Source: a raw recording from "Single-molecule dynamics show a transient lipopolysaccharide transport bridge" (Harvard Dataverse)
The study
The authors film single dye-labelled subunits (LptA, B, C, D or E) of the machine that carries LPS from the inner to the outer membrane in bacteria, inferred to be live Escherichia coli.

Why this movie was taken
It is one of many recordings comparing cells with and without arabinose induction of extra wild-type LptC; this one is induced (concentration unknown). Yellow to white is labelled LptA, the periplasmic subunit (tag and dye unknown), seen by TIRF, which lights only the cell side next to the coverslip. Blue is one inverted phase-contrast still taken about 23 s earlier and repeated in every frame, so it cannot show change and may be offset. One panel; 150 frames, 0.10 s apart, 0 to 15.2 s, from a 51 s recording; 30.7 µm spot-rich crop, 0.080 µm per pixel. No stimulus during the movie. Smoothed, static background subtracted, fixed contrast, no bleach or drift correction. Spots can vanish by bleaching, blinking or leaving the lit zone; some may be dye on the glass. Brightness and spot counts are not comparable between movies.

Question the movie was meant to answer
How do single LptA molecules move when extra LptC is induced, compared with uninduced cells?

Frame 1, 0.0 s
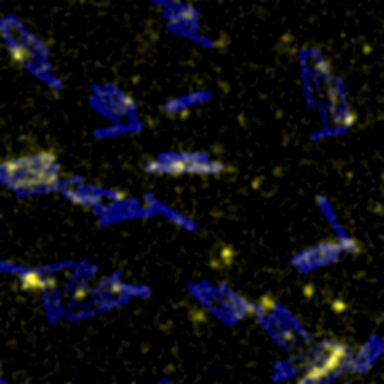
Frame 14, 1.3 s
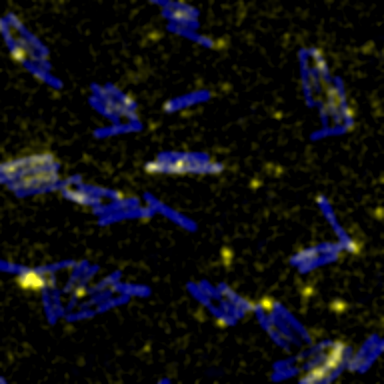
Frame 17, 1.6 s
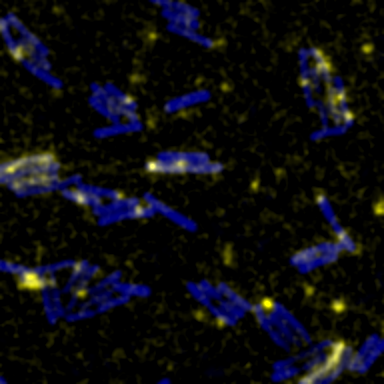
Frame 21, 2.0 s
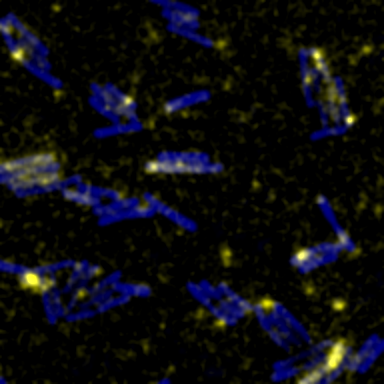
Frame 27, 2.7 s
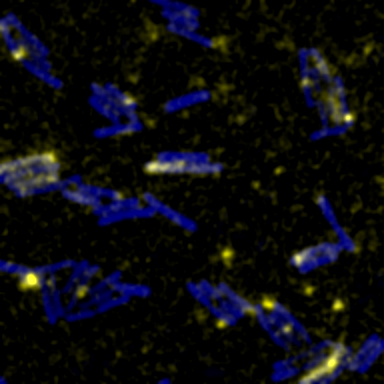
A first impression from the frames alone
Compact LptA occurs in a sliding form distinct from the fixed form, in cells given extra LptC. Frames: compact spots slide about 0.8 µm along opposite edges of the upper-right cluster at 0.4 to 1.3 s and 4.9 to 5.7 s, the second partly reversing, and one in the lower central cluster creeps nearly 0.5 µm in 2 s, while another in the upper-right cluster stays put from 4.3 s. The earlier comparison in the summary found more such roaming in four induced than in two uninduced recordings. Inference: sliding LptA may ride on surplus LptC in the inner membrane without an outer-membrane anchor, so extra LptC could divert LptA from complete bridges. The reversal argues against steady directed transport. LptC is not seen and few fields were compared.

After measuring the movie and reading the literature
LptA wanders more where extra LptC is induced
In four of four recordings of bacteria induced to make extra LptC, labelled LptA spots stayed parked less often than in two uninduced recordings, but one uninduced recording comes close in dim cells, and why the spots wander was not tested.

Whether surplus LptC carries the wandering LptA was not tested and cannot be with these movies: LptC is unlabelled and there is no binding-dead LptC or arabinose-only control.

LptA links the two membranes. Anchored at both ends it should hardly move; held only at the inner membrane it should diffuse. Both behaviours are here. Two of the three named moving spots are clear: one goes about 1 µm along the left edge of the upper-right cluster and partly returns, one goes about 0.9 µm along the right edge, with a possible identity swap early on. The third, in the lower central cluster, is weak because it merges with a neighbour. One spot is tracked in place in all 150 frames. The motion is not directed: in pooled tracks displacement grows sublinearly and reverses slightly more than it persists.

Comparing conditions by linked tracks fails, since shuffled frames also produce 'moving' tracks in induced fields, in one field as often as real order. A neighbour-subtracted measure in dim cells shows 46-61% of spots staying put after 1 s in four of four induced fields, and 75% and 86% in two of two uninduced fields; glass spots give 98-100%. Overlaying uninduced detections to raise crowding did not change it.

Several measurements limit this. With fields as the unit, p is 0.067. In dim cells, one control ties an induced field at a low detection threshold and overlaps at a high one, although all-density cells separate at every threshold. Density of fixed sites overlaps between conditions, so added wanderers are shown but lost bridges are not. Dim induced cells exceed the glass level of fixed sites in only one of four fields. Wanderers in uninduced fields fit a faster diffusion, against one common carrier.

The raw data could bias the result: spot-rich crops were chosen, contrast differs between movies, TIRF projects a curved surface, 0.1 s exposures blur fast molecules, and smoothing merges close spots. These could shift the shares; they do not explain the individual clear movements.

Diffusion with LptC in the inner membrane is the likeliest explanation (about 0.5); surplus LptA or labelling (0.3) and an arabinose or slide effect (0.15) remain. PMC8727689, the nearest paper opened, concerns LptA docking and stability and gives recruitment by LptC only in correct LptB2CFG. The record and file names show this is the comparison behind Figure 2 e-g; the paper could not be opened, so that it reports this is inferred. Nothing firm is left as new.

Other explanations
1. More LptA, or more labelling, in induced cells: anchoring sites fill and the surplus wanders (about 0.3). For: median cell fluorescence 14-26 display units induced, 5-6 uninduced, though contrast differs between movies; fixed-site densities overlap while wanderers are added. Against: the pooled shift persists in the dimmest cells (0.31 against 0.63), where spot densities are closer but still not equal (0.010-0.017 and 0.009 per µm²).
2. Arabinose, growth state, or slide-to-slide difference (about 0.15). For: one date, no vector-plus-arabinose control. Against: no test possible.
3. Tracking or crowding artefact for the whole difference (about 0.05). For: shuffled frames fool the linker; threshold dependence in dim cells. Against: PICS subtracts neighbours, reads glass spots as fixed and is unchanged by overlaid crowding. The overlay does not imitate blur from many unresolved moving molecules.
4. Dye on the glass counted as fixed LptA: real for some spots. Dim induced cells have 0, 0.025, 0.006, 0.008 fixed sites per µm² against 0.013, 0.010, 0.015, 0.038 off cells; above glass in 1 of 4. Uninduced 0.041, 0.017 against 0.002, 0.008 off cells; above glass in 2 of 2.
5. Directed sliding: not supported in the pooled tracks.

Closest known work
PMC10842706 (source; tried, not readable): same recordings and, by file name, the same comparison; differences cannot be stated.
PMC8727689 (opened, passages): nearest opened. LptA is degraded when its docking sites are missing, and recruitment by LptC needs a correct LptB2CFG. Same: LptA state depends on docking. Differs: depletion and bulk biochemistry, no LptC excess, no tracking.
PMC9972910 (opened, passages): LptC overexpression abolishes LptA crosslinking to LptF(R212G). Same: extra LptC redirects LptA contacts. Differs: mutant background, no microscopy.
PMC7237710 (abstract only): thanatin disrupts LptA-LptC and lowers LptA stability.
PMC12738788, PMC10794137, PMC13742822 (passages searched): nothing on LptA mobility; only a short text of the last was available.
Left as new: nothing firm. At most the slower fitted D of wanderers in induced fields.

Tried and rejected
Directed transport. Drift or repeated frames. Mobile-track counts as evidence (fail the shuffled-frame control in induced fields). Sliding as specific to induced cells (wanderers also in 2 of 2 uninduced fields). All fixed spots as bridges (glass dye not excluded; above glass in only 1 of 4 dim induced sets). My first statement that the shift is equally clear in dim cells whatever the threshold: a check shows a tie at 26 and overlap at 60. Loss of bridges under induction: fixed-site densities overlap.

